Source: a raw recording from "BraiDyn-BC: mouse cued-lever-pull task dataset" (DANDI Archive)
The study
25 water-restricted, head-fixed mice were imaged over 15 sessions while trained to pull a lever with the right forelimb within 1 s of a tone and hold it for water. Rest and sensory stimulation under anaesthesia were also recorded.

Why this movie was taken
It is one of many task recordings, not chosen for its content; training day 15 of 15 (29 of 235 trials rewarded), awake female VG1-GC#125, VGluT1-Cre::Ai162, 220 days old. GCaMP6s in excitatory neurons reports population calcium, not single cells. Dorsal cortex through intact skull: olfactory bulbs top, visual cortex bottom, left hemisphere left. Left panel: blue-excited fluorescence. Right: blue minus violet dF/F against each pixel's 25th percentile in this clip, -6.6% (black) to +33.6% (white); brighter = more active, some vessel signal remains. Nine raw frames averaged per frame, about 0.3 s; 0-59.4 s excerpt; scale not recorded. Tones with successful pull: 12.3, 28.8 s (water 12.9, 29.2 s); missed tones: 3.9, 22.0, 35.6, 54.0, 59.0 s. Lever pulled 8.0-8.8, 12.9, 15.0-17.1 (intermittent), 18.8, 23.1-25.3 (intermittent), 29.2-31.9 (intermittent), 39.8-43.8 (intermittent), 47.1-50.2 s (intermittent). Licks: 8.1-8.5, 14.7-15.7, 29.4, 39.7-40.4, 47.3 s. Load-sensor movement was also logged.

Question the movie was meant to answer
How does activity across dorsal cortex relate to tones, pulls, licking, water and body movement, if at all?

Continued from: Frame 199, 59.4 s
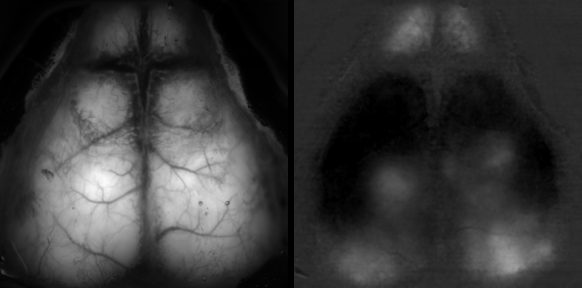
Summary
Excitatory neurons across dorsal cortex fire in shifting regional networks, seen here as pooled GCaMP6s calcium. In this trained mouse, quieter periods (0, 45.9 s) alternate with bilateral bursts that usually start in frontal motor and far-lateral, probably face, cortex. Frontal activity then often fades while central, probably hindlimb or trunk, somatosensory and visual cortex outlast it, fitting movement drive followed by body feedback and arousal. Falls below reference often follow, probably reduced firing, sometimes deepened by delayed blood flow.

Bursts accompanied pulls or licks near 8, 14.7, 23.4, 29.1 and 40.2 s, and one beginning at 46.2 s lasted until a pull at 47.1 s. Others came without logged pulls or licks at 11.7, 37.5, 52.2, 55.5 and 57.9 s; visual cortex dominated the 37.5 s burst and an earlier one at 0.3 s. By 59.4 s frontal cortex was deeply below reference, while non-mirrored central foci, visual cortex and the olfactory bulbs stayed active. Bulb activity often peaked as frontal activity fell, probably with sniffing.

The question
The movie answers this partly. Across 2 s averages, body movement on the load sensor rises with olfactory bulb (r = 0.67) and central somatosensory activity (r = 0.61), but not frontal activity (r = -0.18). Frontal bursts cluster around several pulls and licks (8.1, 29.1, 40.2 s), yet strong ones at 37.5, 52.2 and 57.9 s came while the body was nearly still, pointing to facial movement or internal state. A brief pull at 18.8 s had no burst. Pulling and licking overlap too often to separate.

Tones have no consistent signature: frontal steps followed those at 28.8 and 35.6 s, but on average no more than at random times, and activity had often risen beforehand. Water evoked no broad response before licking began (14.7 s). The rewarded pulls differed: a frontal trough around 12.9 s, but a left-weighted burst at 29.1 s. Left-weighting also occurred at 57.9 s without a pull. Two rewarded trials, coarse load averages, unseen facial movement and residual blood signals limit the answer.

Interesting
1. The olfactory bulbs often brighten as frontal cortex falls (12.3, 30.9, 58.5 s), though both rose at 14.7 s, and they follow body movement. Sniffing may accompany movement bouts, or share a slow arousal rhythm with them. The pattern is moderately sure, its cause unsure. Record nasal airflow and test its lag to both signals across sessions.

2. Central foci can be paired (45.9 s) or non-mirrored (9.6, 59.4 s), perhaps reflecting feedback from different limbs or trunk. Broad central activity follows body movement, but small foci also appear when the load sensor is low (34.2, 45.9, 59.4 s). That they are local is fairly sure; the body parts are guesses. Map them with this mouse's sensory-stimulation recordings and track all four limbs on video.

3. Several strong bursts leave troughs, and at 59.4 s the trough is deepest on the left, which fired harder at 57.9 s. The calcium-independent part of the signal dips about 1 s after bursts, as expected of blood flow, but some troughs (10.5 s) show almost no such dip. Activity-dependent inhibition or uncorrected blood absorption could explain the rest; I cannot choose. Compare calcium-independent GFP mice, improved haemodynamic regression and electrical recordings of spiking during troughs.

